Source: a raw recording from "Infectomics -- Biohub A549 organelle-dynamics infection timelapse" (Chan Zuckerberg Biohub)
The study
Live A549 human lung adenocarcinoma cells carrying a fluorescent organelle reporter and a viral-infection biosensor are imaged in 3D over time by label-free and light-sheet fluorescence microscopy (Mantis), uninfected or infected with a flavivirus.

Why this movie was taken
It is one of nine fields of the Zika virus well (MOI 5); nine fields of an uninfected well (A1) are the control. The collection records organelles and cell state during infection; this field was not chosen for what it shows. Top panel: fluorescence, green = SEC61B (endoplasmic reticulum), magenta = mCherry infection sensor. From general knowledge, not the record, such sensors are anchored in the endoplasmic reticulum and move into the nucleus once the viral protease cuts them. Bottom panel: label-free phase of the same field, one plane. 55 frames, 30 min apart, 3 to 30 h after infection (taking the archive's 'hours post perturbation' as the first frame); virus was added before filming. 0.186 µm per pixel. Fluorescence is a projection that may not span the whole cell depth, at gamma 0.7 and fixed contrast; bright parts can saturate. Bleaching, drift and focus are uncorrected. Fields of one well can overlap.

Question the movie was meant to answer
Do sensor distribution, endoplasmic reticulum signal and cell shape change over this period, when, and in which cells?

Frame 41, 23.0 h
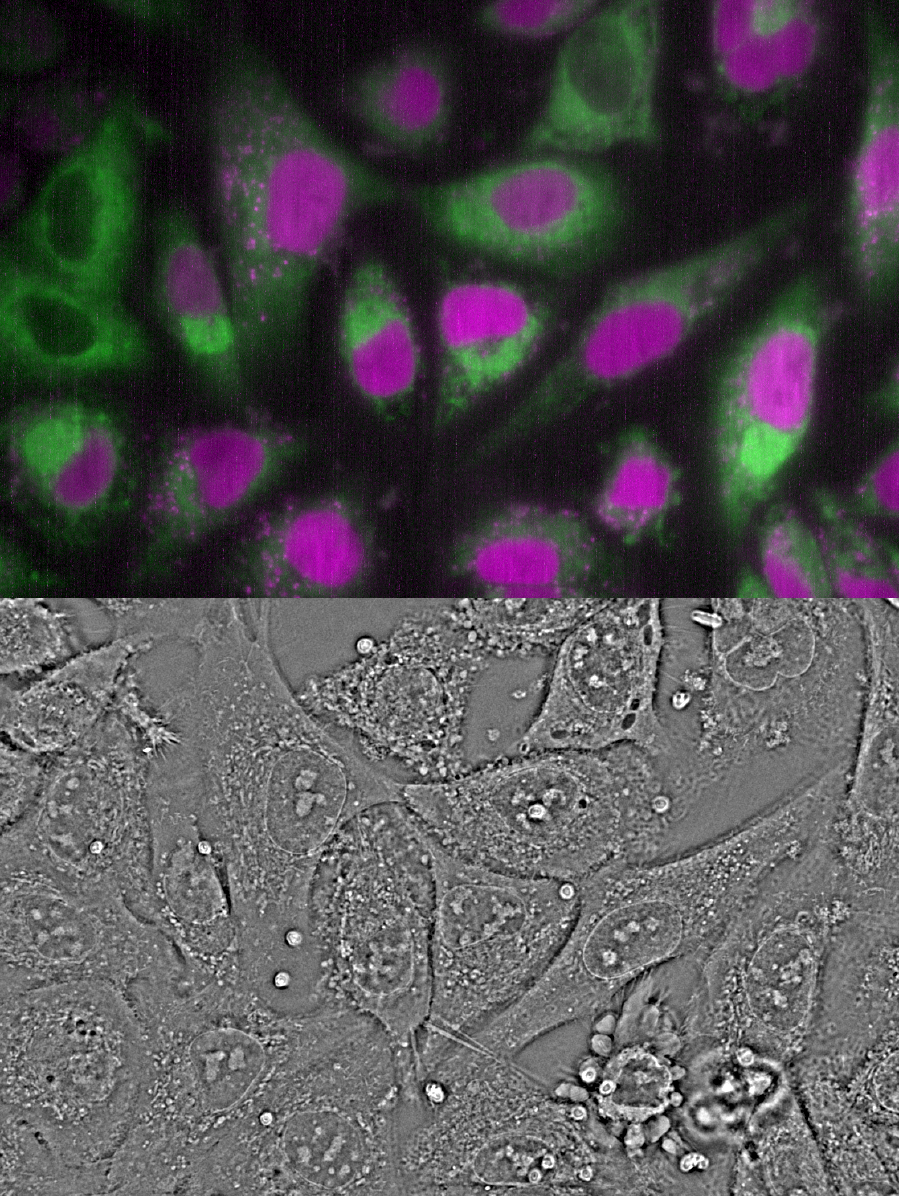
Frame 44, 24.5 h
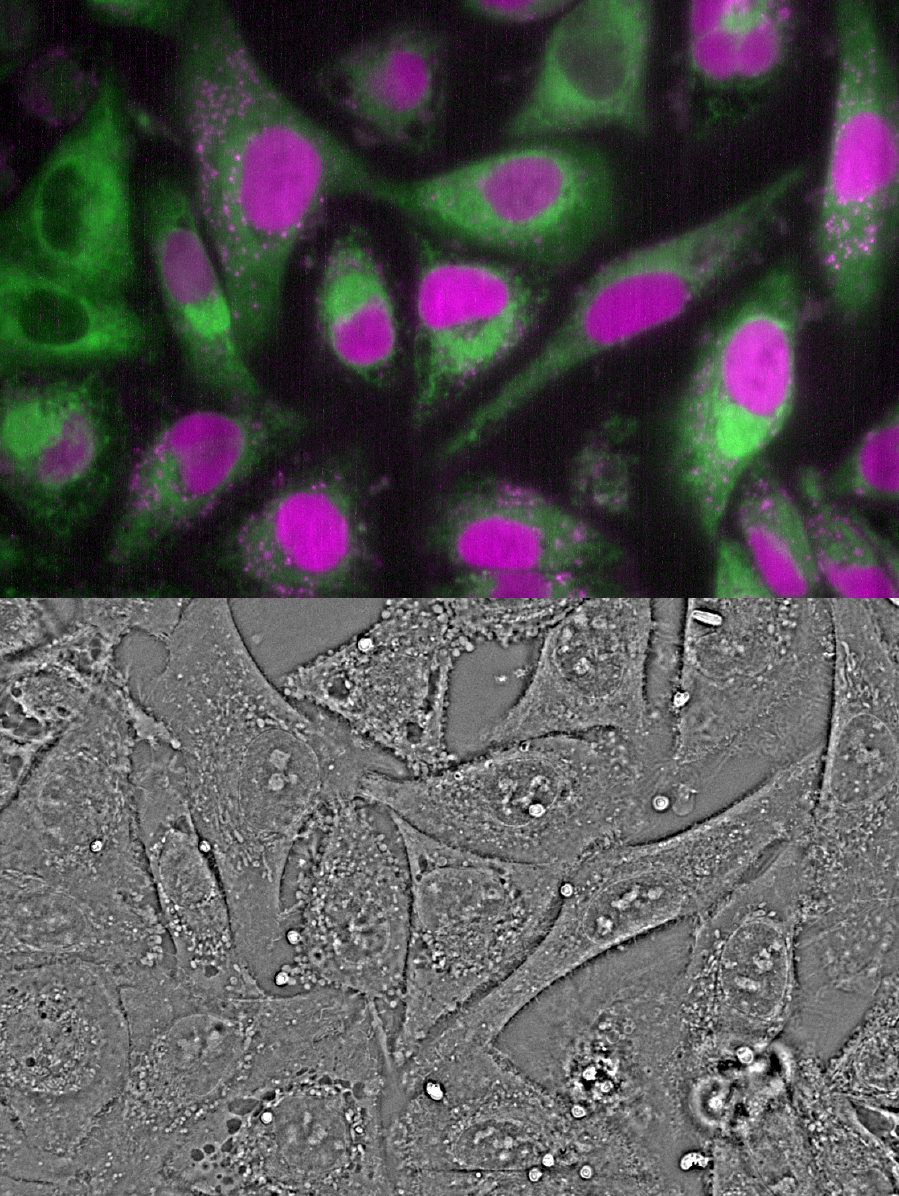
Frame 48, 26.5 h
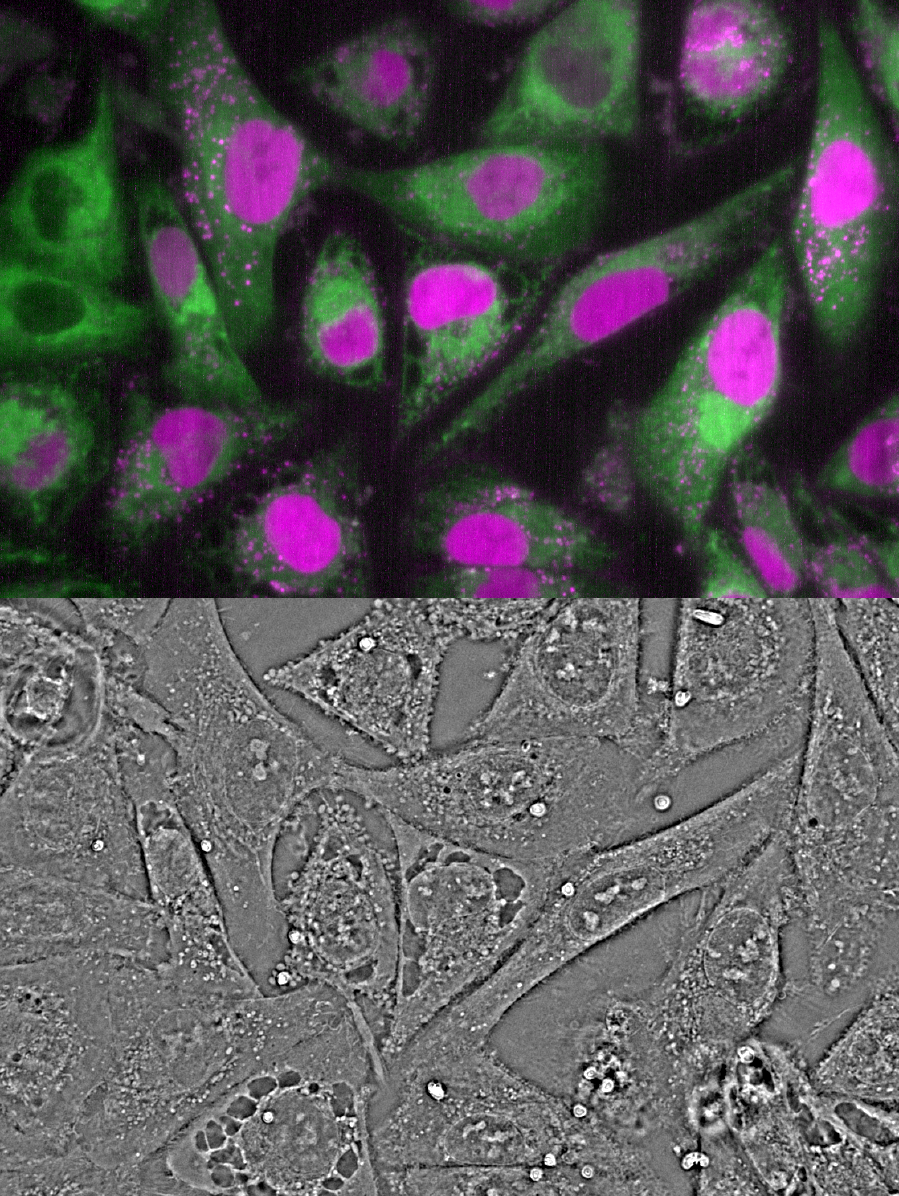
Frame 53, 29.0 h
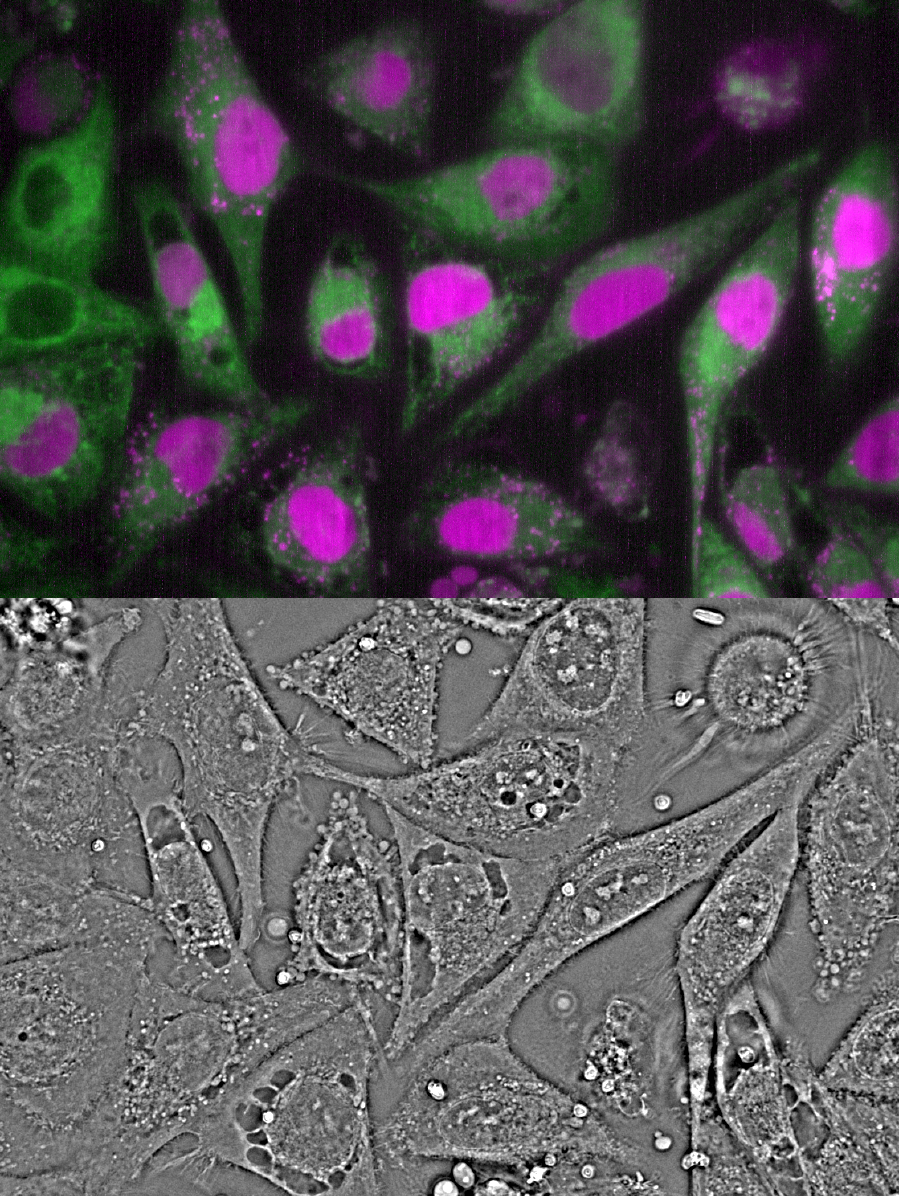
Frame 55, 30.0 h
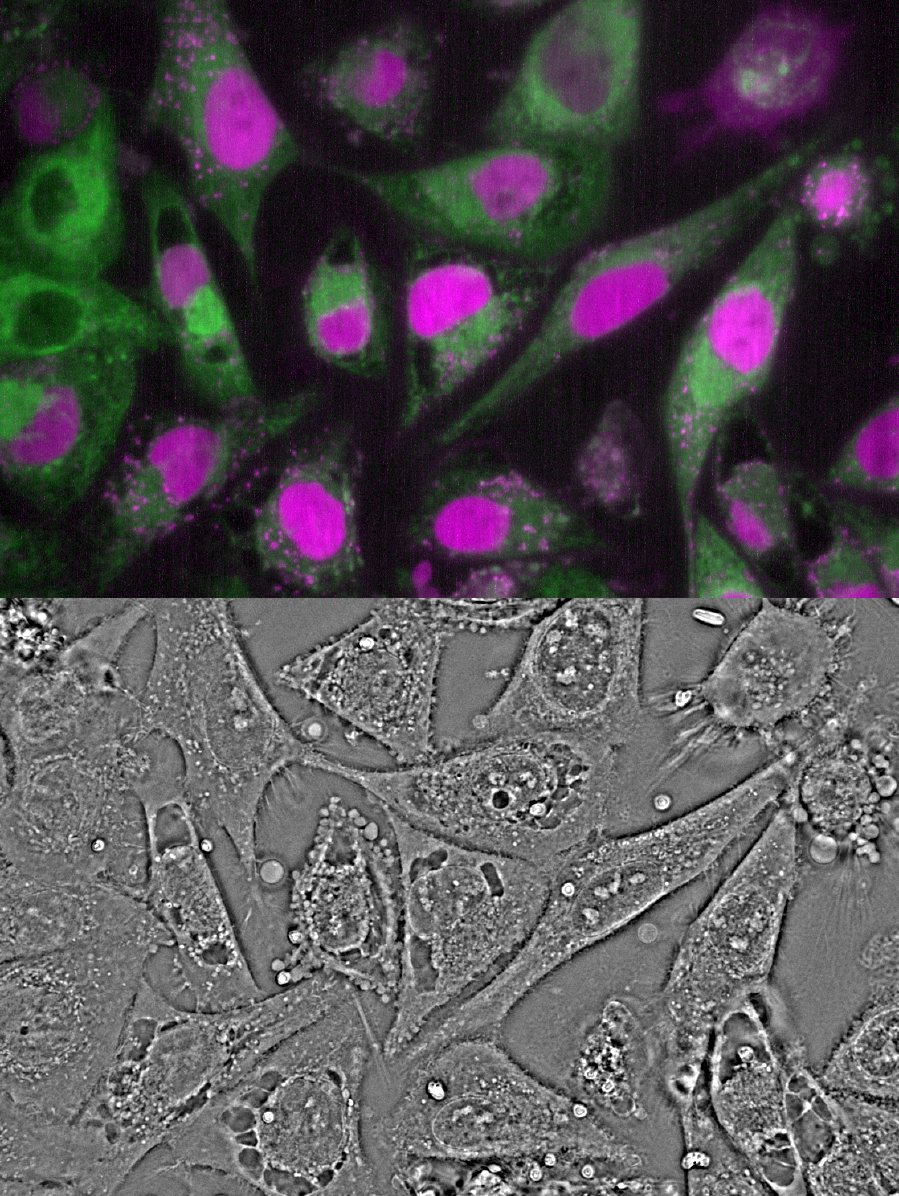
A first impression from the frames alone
Infection-linked vacuoles that exclude both ER reporters, and shrink or become fewer in one cell. Seen: marginal vacuoles appear from about 22-24.5 h, enlarge and push ER and nucleus into a compact core. Near the old corpse they reach roughly 10 µm. SEC61B runs only around or between the gaps, and the bottom cell has fewer by 29 h while still alive with a bright nucleus. Uninfected fields lack comparable vacuoles. Established: Zika can cause ER-derived vacuolation that ends in paraptosis-like death (PMC6971992). Partial recovery in a living cell is not what a one-way death programme predicts. Inference: fluid-filled endolysosomes or macropinosomes that can empty or fuse with the surface are as plausible as dilated ER, because SEC61B is a membrane protein and cannot mark a lumen.

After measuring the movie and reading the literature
Zika-infected cells fill with large merging vacuoles
About 17 to 24 hours after Zika infection, some living lung cells begin to fill with large watery compartments that probably come from the endoplasmic reticulum; in one cell two of them appear to merge, but recovery was not shown.

Three limits come first. No marker here identifies the vacuole membrane, no z-stack gives true volume, and each condition is one well. A test of whether SEC61B outlines the vacuoles was clear in only one of three cells.

What is seen: a minority of cells in the Zika well develop clusters of large, smooth, low-density compartments around the nucleus, in about 8 of 22 cells of this field, 4 of 16 and 2 of 16 in two others, and 0 of roughly 60 in three uninfected fields (eye counts). Control cells sometimes contain isolated small dark spheres. In the bottom cell the vacuoles appear at 24-24.5 h and form a ring within two hours; the other cells followed in this field do so between 24.5 and 27 h. The earliest case in another field began between 17.5 and 19.5 h. Virus as the cause is inferred.

The vacuoles are depleted of both reporters rather than empty of them: sensor signal inside is below the cell-region median but far above background, as out-of-focus haze would give. In the best-resolved cell, SEC61B peaks on the outer wall of 5 of 5 vacuoles, against 4% for shifted masks. In the triangular cell this holds for 2 of 4, and in the bottom cell for 5 of 12 and 3 of 11, against 10-17%. Two of six hand-drawn profiles showed no clear peak. Dilated ER remains the best reading, helped by thin septa and a crescent along one nucleus, but endolysosomes with ER pressed around them are a serious rival.

Shrinkage is not established. Large vacuoles in the bottom cell fall from 14 to 10, but area is 95 um2 at 26.5 h and 90 um2 at 30 h, and the peak between contains edge errors. One septum visibly breaks, which suggests merging. In another cell one vacuole group falls from 105 to 34 um2 while another persists; the hand-drawn total drops 17%.

Could processing produce this? The vacuoles themselves, no: phase and SEC61B agree. The apparent loss, yes: phase is a single plane, the bottom cell moves and is cut by the frame edge, and the fluorescence projection can blur, hide or create rims by mixing depths.

One vacuolated cell survives from 19.5 h to the end, and one neighbour died at 23 h without large vacuoles half an hour before. These are single cells and show no rule.

ER-derived vacuolation by Zika is known, from the opened review PMC6971992 and two cell studies. The primary paper was unavailable. What remains is a live A549 example with one apparent merger.

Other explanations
1) Swollen endolysosomes or macropinosomes with ER pressed around them, about 25%: compatible with all dark lumens and with the weak rims in 2 of 3 cells; against it, thin SEC61B septa and the nuclear crescent. 
2) Mixed vacuole types between cells, not excluded and included within the above uncertainty. 
3) Real emptying or recovery, about 15%: for, arc group 105 to 34 um2 in one cell and narrowing in the bottom cell; against, bottom-cell area flat from frame 48 to 55 and total loss of only 17% by hand in the second. 
4) Apparent loss from vacuoles leaving the phase plane: cannot be tested without z; septum breaking argues it is not the only cause. 
5) Well or culture effect rather than virus, about 10%: one well per condition. 
6) Optical artefact as the whole cause, under 2%: phase voids and SEC61B voids coincide.

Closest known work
Nearest opened: PMC6971992 (review), which reports time-lapse and EM evidence of extensive ER-derived vacuoles in Zika-infected cells ending in paraptosis-like death (citing Monel 2017). Same: large vacuoles of ER origin in infected cells. Differs: no account of merging or shrinking in the passages read. 
PMC5470047 (Monel 2017, the primary paper): not available, so prior ER-marker rims or dynamics may already be shown there. 
PMC9555206 (opened): vacuoles in infected neural progenitors by EM; names HeLa, fibroblasts and astrocytes for Monel. 
PMC7508361 (opened): vacuolation in infected myoblasts at 48 h, EM. 
PMC9640912 (opened, search words not found): live protease-cleaved ER reporter, dengue. 
PMC7708840 and PMC13288479 (abstracts only): other Zika ER or juxtanuclear changes. PMC11581322 (abstract only): transient vacuolation by BK polyomavirus. 
LEFT AS NEW: only a live single-cell time course in SEC61B-labelled A549 with one apparent merger; not shown to be absent from Monel 2017.

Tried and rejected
Whole-field phase segmentation: 170 and 140 objects in Zika frames but 116 in a control, because it marks cell edges; it gives no usable infected-control contrast, so that comparison is by eye. Seeded growth in the second cell leaked and missed vacuoles, giving 283, 142, 177, 128, 142 um2; replaced by hand polygons. Signal fading: in the bottom cell sensor and SEC61B change little from frame 48 to 55 (0.737 to 0.717; 0.181 to 0.171). The rim test came out weak in two of three cells. Vacuolation as a one-way death programme could not be tested: filming ends at 30 h.

